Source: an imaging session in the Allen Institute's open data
# Looking at one place, releasing out of step: synapses near the surface of mouse visual cortex

Two synapses lie 2.4 µm apart beside a dendrite in the primary visual cortex of a mouse. One receives extra glutamate when stripes drift in one direction and none when they drift the opposite way. Its neighbour, judged by the total amount of glutamate, does not respond at all. Yet the neighbour's glutamate rises and falls with each passing stripe, so punctually that its timing reveals which point on the screen it is watching.

Much of what these dendrites are told about a moving pattern lies in such timing. A third of the recorded inputs follow individual stripes, and most of those watch the same small part of the visual field. They release at different moments, so their sum is fairly steady, but many favour the same axis of motion, and that preference survives the summing. A few inputs also respond after the pattern has gone. All of this comes from six minutes in one mouse.

## The dendrites and the experiment

A cortical pyramidal neuron receives thousands of excitatory synapses, mostly on small protrusions called spines. Near the cortical surface, the axons that supply them come from nearby neurons, from other cortical areas and from the thalamus. Glutamate arriving at a spine reports what one such axon delivers, before the receiving cell combines it with anything else.

The animal was a wild-type male, about six months old, whose labelled neurons carried the fast fluorescent glutamate sensor iGluSnFR4f. Other work shows that this sensor can resolve release at single synapses in the living brain (Aggarwal and colleagues, Nature Methods, 2025). A two-photon microscope sampled selected stretches of dendrite more than 100 times a second. Seven stretches lay 72 µm deep, probably in layer 1, and held 46 sites of glutamate signal. A few small patches 103 µm deep held two more.

The dendrites are spiny and so probably belong to pyramidal cells. Whether they all belong to one cell is unknown. A cell body was also scanned for voltage, but that trace was not available, so this is an account of input alone. Each site is a presumed synapse, although the dimmest may be noise and close neighbours may be one synapse counted twice. The sites hold only about 7% of the fluorescence, so the summed signal from the scanned patches also includes unresolved synapses and background glutamate.

The mouse was head-fixed, had no task and could walk on a disc. It saw full-screen gratings, with stripes repeating every 25° of visual angle, drifting at two cycles per second. Each lasted two seconds and was followed by one second of grey. Fourteen directions, from 0° to 292.5°, appeared seven times each, mixed with seven stationary gratings and seven blank trials. Responses below are percentage changes in fluorescence from the grey-screen level, and ± gives a standard error.

## The summed input is fast and leans towards one axis

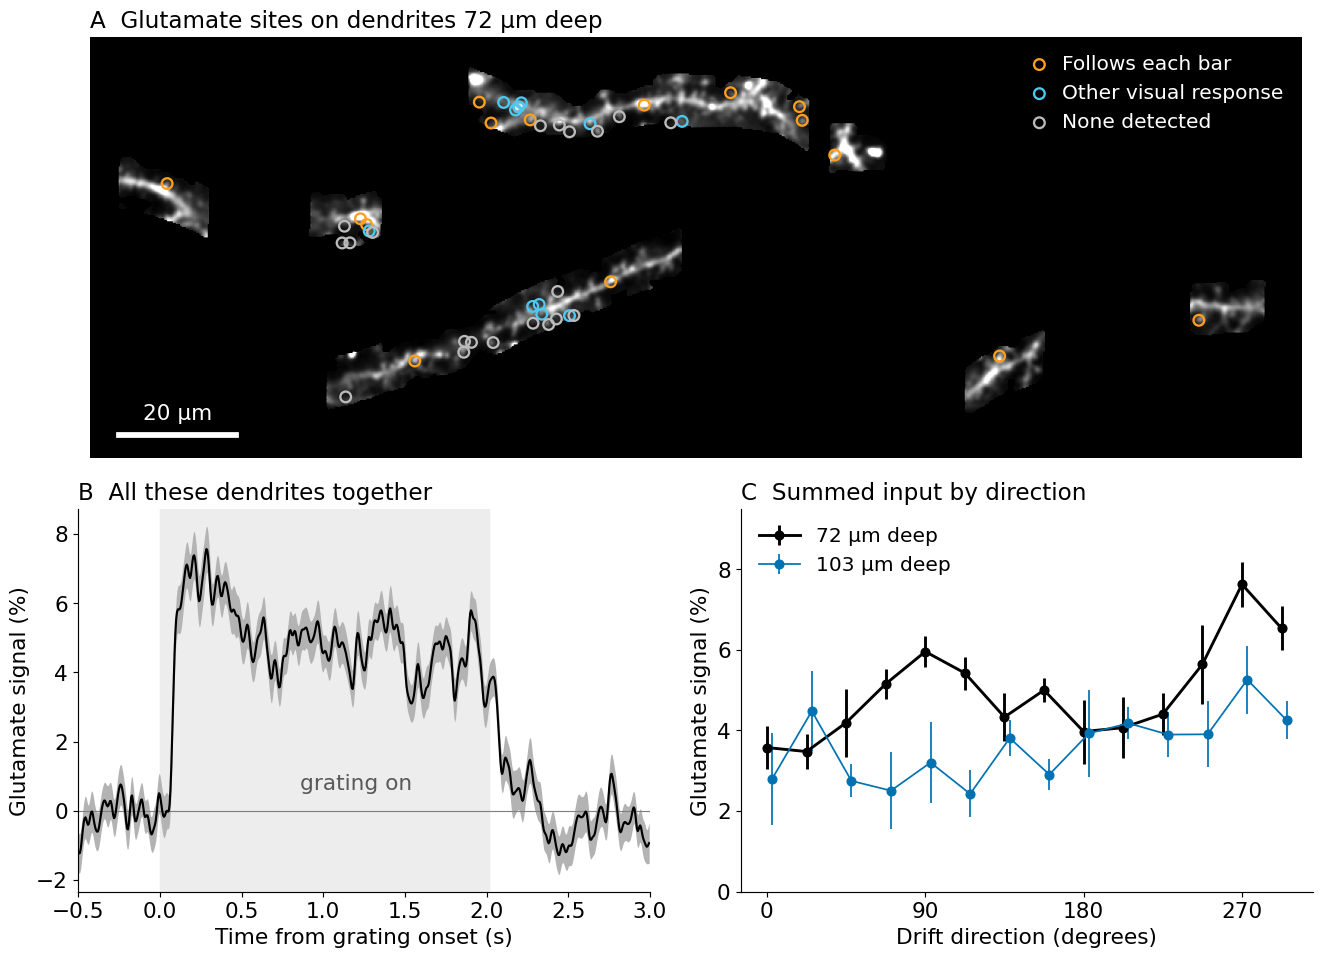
Glutamate on the upper dendrites reached half of its initial rise 83 ms after a grating appeared (95% interval, 76 to 93 ms). It averaged 6.3% between 0.1 and 0.5 seconds and 4.6% during the final second. The deeper patches responded by 3.6%. Blank trials produced no reliable response, and the signal stayed flat for the first 50 ms of a grating, which argues against light from the screen as its source. Red fluorescence also rose, by 1.7%, only partly through leakage from the green sensor, so a small share of the rise may not be glutamate.

Of the 48 sites, 23 increased their mean glutamate during gratings, by a median of 8.5%. Four stood out, at 22 to 28%. At most two were suppressed, by about 6%. Counting every kind of response to a drifting grating, 21 of the 24 brighter sites were visual, against 7 of the 24 dimmer ones. The apparently silent sites may therefore just be hard to see.

Twelve sites were tuned in their amount of glutamate, four very clearly and four only marginally. Some preferred a single direction, others both directions along one axis. On trials set aside from choosing the preference, the twelve averaged 27% for their best direction and 2.5% at right angles to it. The sum was far less selective. Every direction drove the upper dendrites, from 3.5% for the weakest to 7.6% for the strongest.

That sum did have a bias. Directions near the 90–270° axis, nominally horizontal stripes moving up or down, evoked 6.1%, against 4.0% near the perpendicular axis (p < 0.001 against shuffled trials). The difference held in both halves of the session and during both rest and walking. Among the individual sites it came from the tuned minority, eight of which preferred directions near this axis. The other 36 gave 5.6% on each axis. The deeper patches showed no such bias.

These dendrites thus seem to receive a broad base of excitation, tilted by selective synapses that largely agree. The tilt could reflect the receiving cell's choice of partners, or simply the axons on offer. Axons reaching visual cortex from the lateral posterior thalamus, for example, are known to favour some orientations strongly (Kondo, Kiyohara and Ohki, Frontiers in Neural Circuits, 2022).

## A third of the inputs follow each stripe, out of step

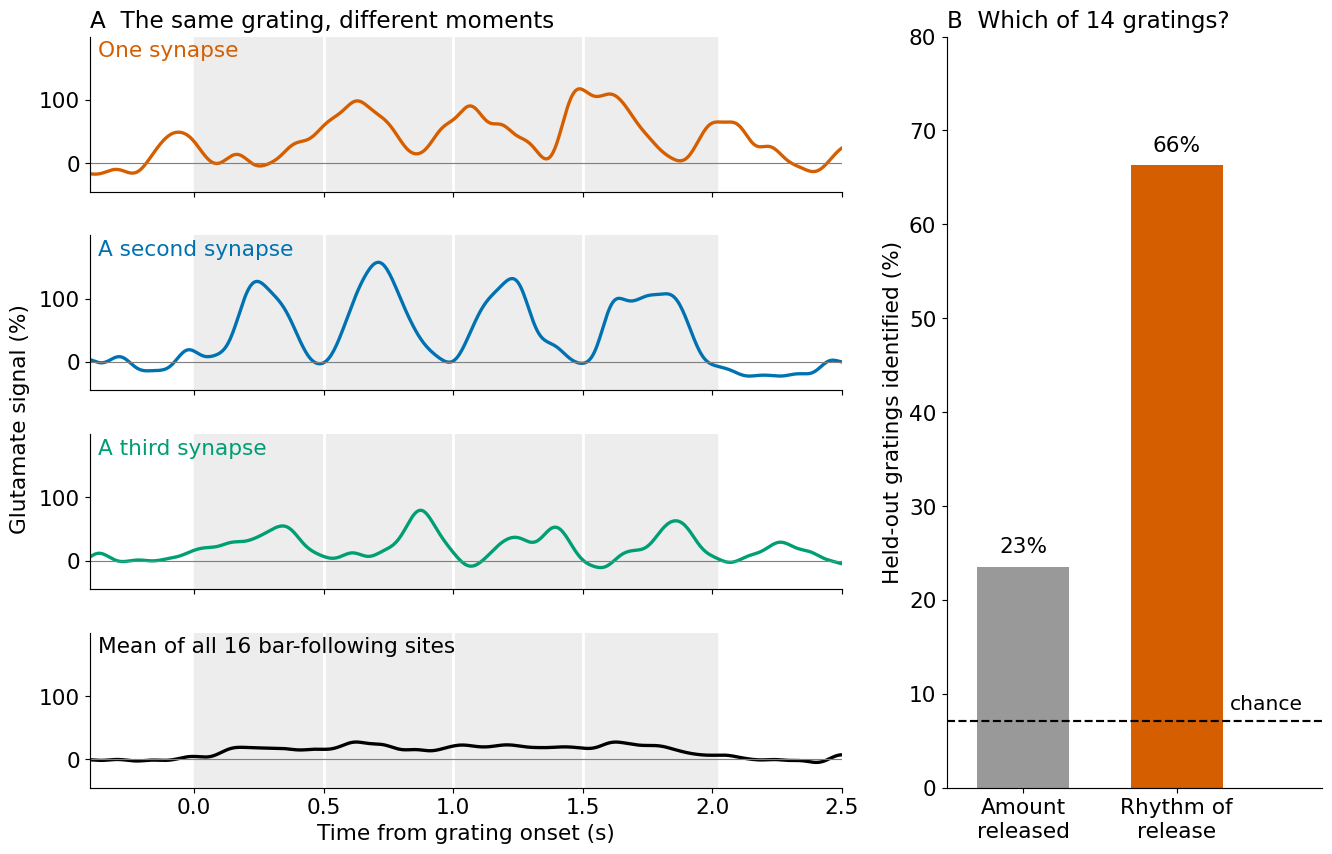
At 16 sites, glutamate rose and fell twice a second, with timing that repeated from trial to trial. No site did so at any of six other frequencies examined. Six of the 16 showed no reliable direction tuning in their mean signal.

The figure shows three synapses that all respond strongly to the 270° grating, each averaged over seven trials. Within each 500 ms cycle, the first peaks at about 90 ms, the second at 220 ms and the third at 350 ms. They agree about which grating is effective, yet they take turns in reporting it.

Across all directions, the rhythm's amplitude from mean to peak ranged from 8 to 32% among the 16 sites, with a median of 12%. In the average of the 16, it fell to 3.5%. Unrelated timing would leave about 4.5%, and the observed cancellation was within the range of chance. The inputs are therefore scattered in time, with no evidence that they are arranged to cancel. Their shared preference did not cancel: together they rose by 15% near the 90–270° axis and 6% near the perpendicular one. Over the whole of the upper dendrites, a ripple of 1.6% rode on a steady rise of 5.0%.

The rhythms were informative. From the mean glutamate at all sites, a held-out trial could be assigned to the correct one of 14 gratings 23% of the time, where chance is 7%. From the size and timing of the rhythms, the figure was 66%, against 27% from their size alone. This advantage depends on each grating starting from the same position every time. Timing tells where the stripes are, and would not by itself identify direction in an unpredictable scene.

The likely sources are neurons that respond to light or dark at particular positions, such as thalamic relay cells and cortical simple cells. Pooling such inputs at different phases is the classical recipe for a complex cell, which responds to a pattern wherever its stripes fall. If these branches share a cell, it receives the ingredients for that recipe. Whether it uses them that way depends on synaptic strengths and inhibition, which were not measured.

## Neighbouring synapses can carry different messages

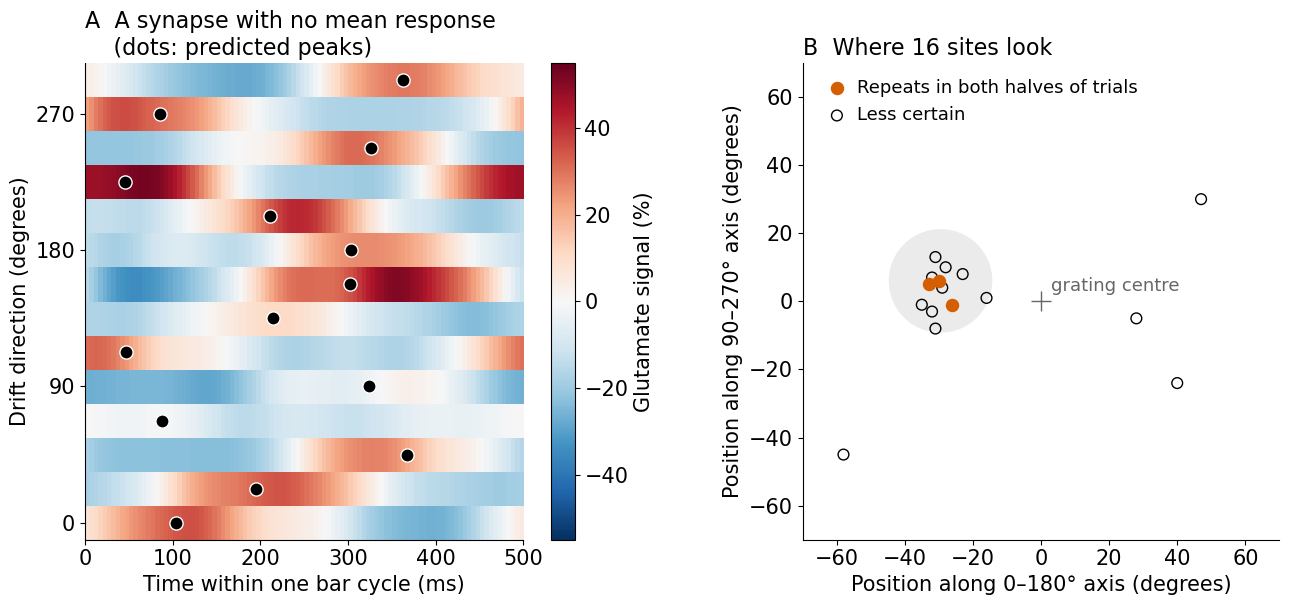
The synapse from the opening paragraph changed its mean glutamate by 0 ± 2% during gratings. Its rhythm, however, had an amplitude of about 26% and was present for most directions, though weak around 70–90°. Glutamate fell below the grey-screen level during part of each cycle. The axon therefore probably releases continuously, and the stripes push that release up and down.

Its timing obeyed simple geometry. If an input watches one point, the moment at which a stripe crosses that point is fixed by the direction of drift. A point located from 13 directions predicted this synapse's peak for the remaining direction with a median error of 19 ms. Guessing would give 125 ms. This was the best of the 16 rhythmic sites, whose typical error was about 80 ms. In the left panel, the black dots are the predictions and the red bands are the measured peaks.

This is how a linear relay cell of the visual thalamus would be expected to behave. Linear cells outnumber nonlinear ones there by about nine to one (Denman and Contreras, Frontiers in Neural Circuits, 2016), and thalamic boutons sensitive to stimulus location are common at this depth (Zhuang and colleagues, Cell Reports, 2021). A thalamic origin remains a guess, since the axon was not traced.

The synapse 2.4 µm away, not necessarily on the same branch, raised its mean glutamate by 50% for the 270° grating and changed by −5% for the opposite direction. For its three best directions, it peaked within about 20 ms of its neighbour. Spillover is an unlikely explanation. The neighbour's mean stayed flat for those gratings, and its rhythm continued for others that left the selective synapse silent.

Other neighbours showed little sign of acting together. Sites 1.5 to 3 µm apart had trial-to-trial fluctuations correlated at only 0.02, much like the 0.003 for sites more than 30 µm apart. Only pairs closer than 1.5 µm shared much, at 0.20, and those may be single synapses split in two. This fits adjacent spines being served by different axons, but is weak evidence: much of the fluctuation is measurement noise, and only five of the 24 neighbouring pairs joined two visually driven sites.

## Most rhythmic inputs watch the same part of the scene

Provided the eyes stayed fairly still, the same geometry gives a best-fitting position for every rhythmic site, shown in the right panel above. Twelve of the 16 fell within 15° of one spot, about 30° from the centre of the grating pattern. Their median distance from that spot was 7°. In 1,000 shuffles of the direction labels, no cluster anywhere held more than nine.

The cluster is more certain than its members. Only three sites returned the same position, to within about 2°, from separate halves of the trials. Those three lay up to 119 µm apart in the tissue and less than 10° apart in visual space. The four outlying positions may be errors, because repeating stripes make several locations look alike. They are not good evidence for inputs from distant parts of the scene.

A shared location is what the orderly map of visual space in this cortex would predict. It also suggests why the rhythms disagree. With stripes 25° apart, a displacement of only 6° along the direction of drift shifts a response by a quarter of a cycle. Small differences in position, together with preferences for light or dark, are enough to spread the inputs around the whole cycle.

## Some inputs fade, others persist, and one marks the end

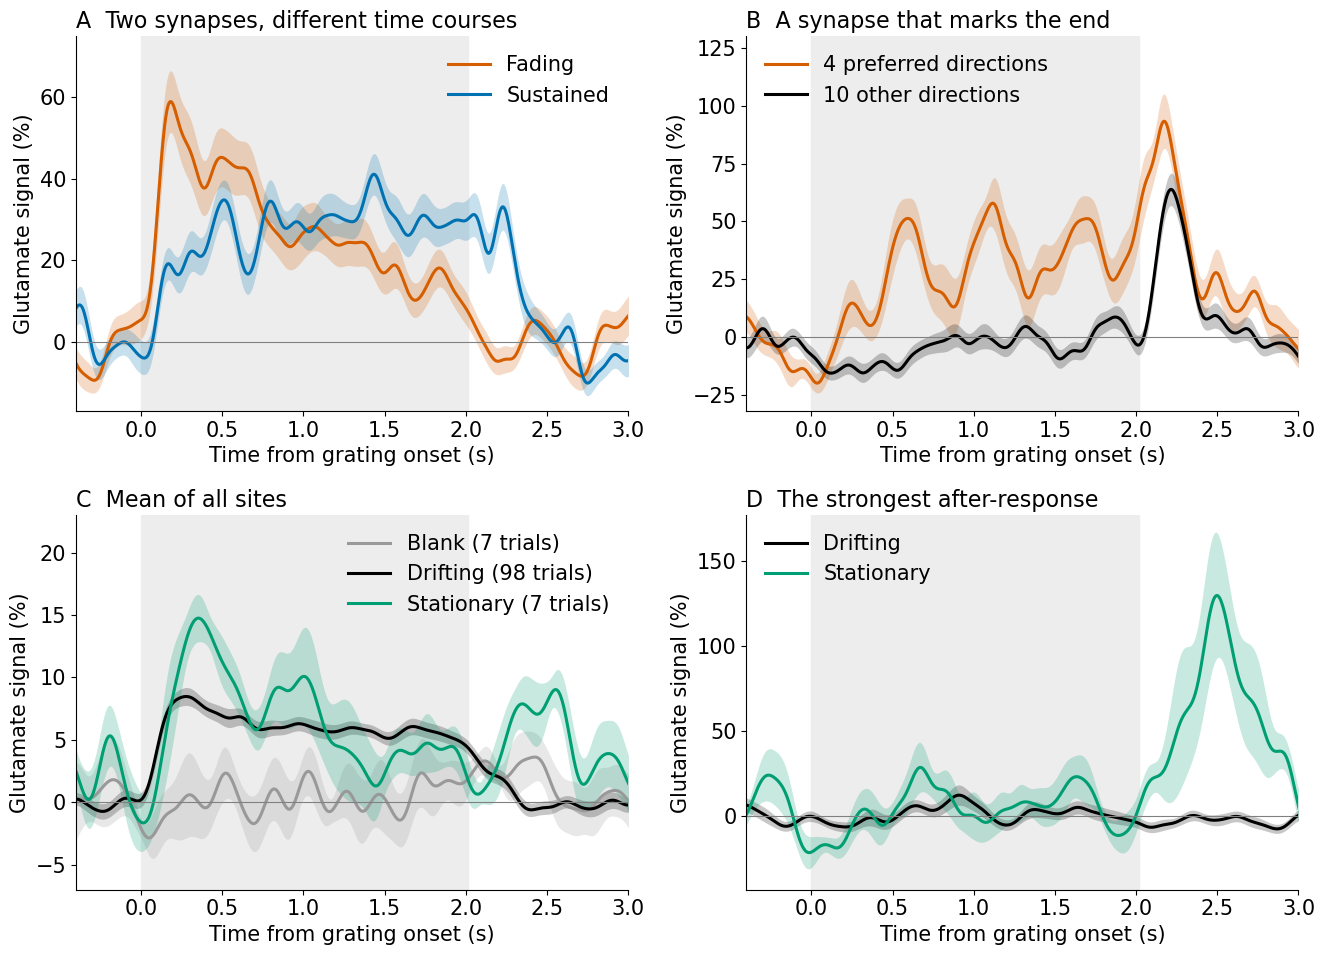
The modest decline of the summed signal conceals quite different time courses. Five sites faded reliably during a grating. One fell from 47% early in the response to 19% in the final second. Another fell from 19% to 2%, reporting little except the onset. A site in the deeper plane rose more slowly and then held near 30%. These were stable traits: among the 23 responsive sites, the amount of fading on alternate trials correlated at 0.74. Fading could arise from adaptation in the sending neuron or from depletion of vesicles at its terminal, and glutamate alone cannot separate the two.

Only one synapse clearly grew during the grating, and it gave its largest response when the grating disappeared (panel B). Its glutamate peaked at 80%, 0.2 seconds after the screen turned grey, in a burst about 0.2 seconds wide. No other site had a reliable burst of this kind.

While the grating was on, this synapse was selective. Four neighbouring directions raised its signal by 32%, and the other ten lowered it by 5%. At the ending it was much less selective, averaging 71% after the preferred directions and 52% after the others. Blank trials ended without a burst, so the synapse was not simply keeping time with the trial sequence.

The same input therefore signals a direction of motion during the stimulus and a disappearance just afterwards. One possible mechanism is rebound in the sending neuron when broadly tuned inhibition is withdrawn. Another is an ordinary response to the change in local brightness as the stripes turn grey. The burst did vary with direction, from 9% to 90%, so the final image may well matter.

## A stationary grating may leave an after-response

Averaged over their two seconds, drifting and stationary gratings drove the sites about equally, by 6.2% and 6.7%. Their aftermaths differed (panels C and D). From roughly a quarter to three quarters of a second after a drifting grating, glutamate was back at baseline, at −0.2%. After a stationary grating it fell to baseline and then rose again, to 6.2% (p < 0.001). It was above baseline on all seven trials. Drifting gratings of the same orientation left nothing comparable, at −1.0%.

Three sites supplied more than half of this effect, with after-responses of 86%, 59% and 30%. The strongest had barely responded while the stationary grating was visible. It peaked about half a second after the grating vanished, distinctly later than the end-marking synapse. It was also erratic, more than doubling its fluorescence on four trials and doing almost nothing on three. Large after-responses occurred both at rest and during walking.

A plausible explanation is the neural counterpart of an afterimage. Stationary stripes adapt each patch of retina to light or to dark, so that a grey screen then acts like the reversed pattern. Drifting stripes expose each patch to both and leave no such imprint. The simplest version predicts that sites least driven by the pattern should respond most afterwards, but the sites showed no such relation. The effect was also found by inspection, rests on seven trials of one pattern, and differed only marginally from blank trials (1.3%, p about 0.05). It needs repeating.

## Walking and the previous grating change little

Locomotion commonly increases the visual responses of pyramidal neurons in this area (Pakan and colleagues, eLife, 2016). Here the mouse moved for about a third of the time, in short, slow bouts. Summed glutamate on the upper dendrites was 5.0% on 34 walking trials and 5.1% on 56 still trials. Allowing for direction and for each trial's starting level, an increase of more than about a third of the response is unlikely.

The individual sites averaged 6.8% during walking against 6.1% at rest, a difference within noise, and no single site changed reliably. Before 13 clear starts of walking, summed glutamate gave no warning, changing by 0.4 ± 0.7% in the last half second. The sites rose by 3.0 ± 1.0% in the second after a start, but the dendrites as a whole did not, so that rise is uncertain.

Walking might raise a cell's firing through inhibition or neuromodulation while leaving its glutamate input nearly unchanged. It is equally possible that this mouse never ran hard enough to change state. Its eyes were not filmed, so arousal is unknown.

The previous grating left no detectable mark on the next response either. Summed glutamate was 5.1% after a grating of similar orientation and 4.6% after a nearly perpendicular one, a difference within noise. Tuned synapses were no weaker after a grating they preferred. The summed response also held steady through the session, at 5.1%, 4.8% and 4.9% in successive thirds. Whatever makes some inputs fade during a grating does not appear to accumulate from one to the next.

## What the dendrites are given

In this mouse, single synapses carried specific and varied messages: the brightness at one point, a direction of motion, an onset, an ending. Brain movement is an unlikely source of that variety, since it accounted for less than 3% of the quarter-second fluctuations at any site and the rhythms survived its removal. Adding the inputs together discards much of the timing and leaves a prompt, sustained signal with a preference for one axis. The open question is whether a receiving neuron reads only that sum, or whether its branches give extra weight to neighbouring synapses that happen to release together.

